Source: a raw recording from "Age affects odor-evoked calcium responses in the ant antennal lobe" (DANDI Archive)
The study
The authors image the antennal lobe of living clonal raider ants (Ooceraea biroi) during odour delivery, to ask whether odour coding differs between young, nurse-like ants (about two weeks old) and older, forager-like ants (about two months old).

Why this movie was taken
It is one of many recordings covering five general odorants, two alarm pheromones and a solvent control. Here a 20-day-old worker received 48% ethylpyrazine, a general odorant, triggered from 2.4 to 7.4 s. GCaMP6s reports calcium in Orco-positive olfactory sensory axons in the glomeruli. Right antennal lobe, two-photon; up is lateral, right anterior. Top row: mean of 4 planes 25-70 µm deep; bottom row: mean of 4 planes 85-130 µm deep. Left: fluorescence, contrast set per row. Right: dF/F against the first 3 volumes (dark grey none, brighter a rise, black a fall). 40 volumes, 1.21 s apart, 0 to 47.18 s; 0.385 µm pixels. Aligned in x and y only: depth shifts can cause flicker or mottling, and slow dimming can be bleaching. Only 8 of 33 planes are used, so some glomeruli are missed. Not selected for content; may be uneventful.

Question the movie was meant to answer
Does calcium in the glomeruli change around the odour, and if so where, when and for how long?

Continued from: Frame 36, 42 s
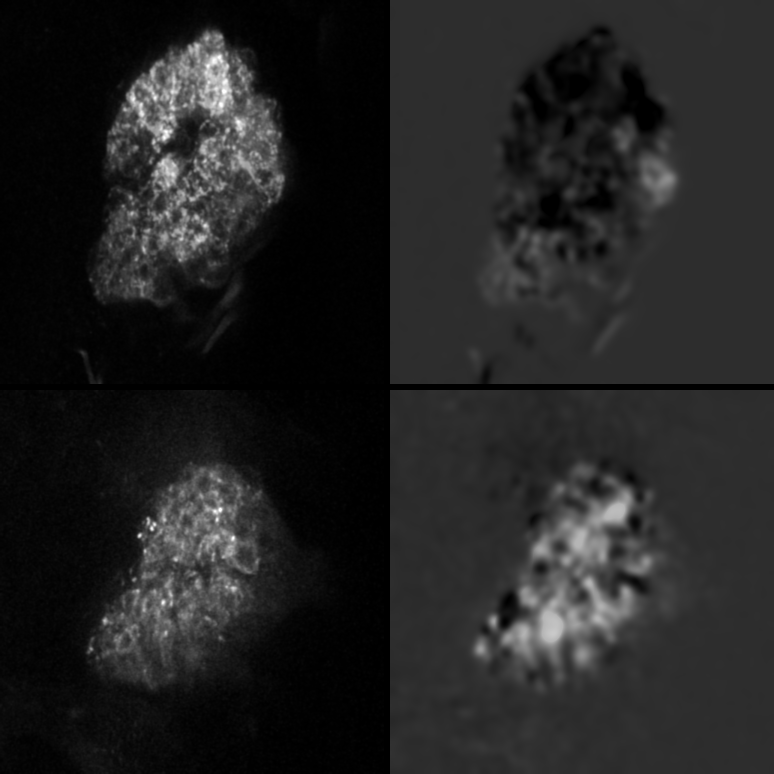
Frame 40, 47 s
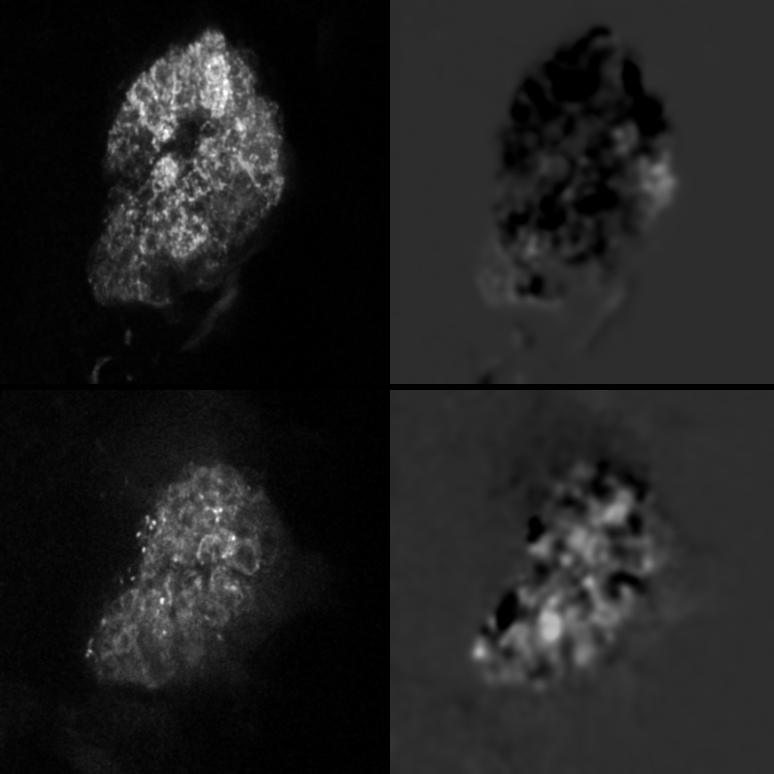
The antennal lobe ends the recording with most of its deep calcium cleared and without clear new odour input. The mean deep signal falls to about +12%, although the tissue still lies much as it did at 40 s, when it was near +40%. A depth offset that remains in place cannot be what held the deep lobe bright. Dimming, which leaves the shallow lobe about 17% below its start, adds to the fall.

Rocking continues: the posterior dark spot is compact at 45 and 47 s but reduced at 44 and 46 s, when a ring-shaped rise sharpens just lateral to the cleft at the anterior edge. This alternation fits moving tissue better than axon terminals gaining and losing calcium.

The anterolateral terminals switch between compact and bar-like shapes with the movement and weaken to about +64%. The round medial patch remains near +94%; it joined only with the late, broad rise, so it is a weaker candidate for an odour response.

The shallow anterior terminals become patchier but remain about 40% above baseline. Overall, the local rises near 5-8 s, shallow anterior and deep anterolateral, best support odour-driven input, and they outlast the odour by tens of seconds.

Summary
Odour receptors on the antenna drive sensory axons, whose terminals take up calcium in the lobe's glomeruli and release transmitter onto projection neurons and local interneurons. GCaMP6s reports only this Orco-positive input. At 0 s the terminals were at rest, though tissue movement already mottled the dF/F. After the 2.4 s trigger, a shallow anterior glomerulus-sized patch gained calcium from 4.8 s. A deep anterolateral patch was rising by 6 s and rose steeply at 7 s, followed by the lateral tip at 8 s and a mid-lateral patch at 10 s. From 10-11 s a rise filled most of the deep lobe and the posteromedial end of the shallow lobe. It doubled the mean deep signal by 16-18 s, halved by about 30 s and was near +12% at 47 s. The tissue also drifted and rocked, in a pattern resembling muscle contraction or haemolymph pulsation. This redrew outlines and edges, but the mean deep signal fell even between volumes in matching positions, so the broad rise was probably mostly calcium. The shallow anterior terminals never returned to baseline. Falls spread through the shallow lateral half, fitting drift and bleaching better than inhibition.

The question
Yes, with limits. Calcium rises after odour onset in a shallow anterior patch (from 4.8 s, about +75% at 10-18 s, half that by 36 s, still about +40% at 47 s) and a deep anterolateral patch (from 6 s, about +220% at 12 s, half that between 30 and 40 s, +64% at 47 s). The lateral tip is a third site and the mid-lateral patch a weaker candidate. Both main sites and the lateral tip responded, more weakly, in a second trial of the same odour in this ant. The shallow anterior site also responded in two other ants, outlasting the odour there too. The responses therefore outlast the 7.4 s closure by tens of seconds, although movement and bleaching make exact decay times uncertain. The broad deep rise is probably calcium, but its link to ethylpyrazine is unsure: it was absent from the second trial and appeared with 3-hexanone. Without the solvent control, odour specificity is not established.

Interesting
1. Glomeruli join in sequence: the shallow anterior and deep anterolateral sites lead, within about one volume of each other, the lateral tip follows by 1-2 volumes, and the rest of the deep lobe later still. Receptor types may differ in sensitivity, so some reach threshold only as odour accumulates. Confidence is moderate for the early order, which recurs in the repeat trial for the two deep sites, and low for the cause. Faster imaging across a concentration series, with an odour sensor at the antenna, would test it.

2. The same ant and odour gave a broad deep rise here but only the local sites in another trial. The effective dose, adaptation or the ant's state may decide how far input spreads. The difference is clear; its cause is a guess, and movement adds to the pattern. Repeated trials with solvent interleaved, three-dimensional registration and a calcium-insensitive reporter would test it.

3. A compact shallow glomerulus just medial to the dark core stays bright throughout without a sustained, clear dF/F rise. It may have dense axons, high reporter expression or high resting calcium. The brightness is clear; its cause is a guess. A structural reporter, axon counts and silencing antennal input would separate these.

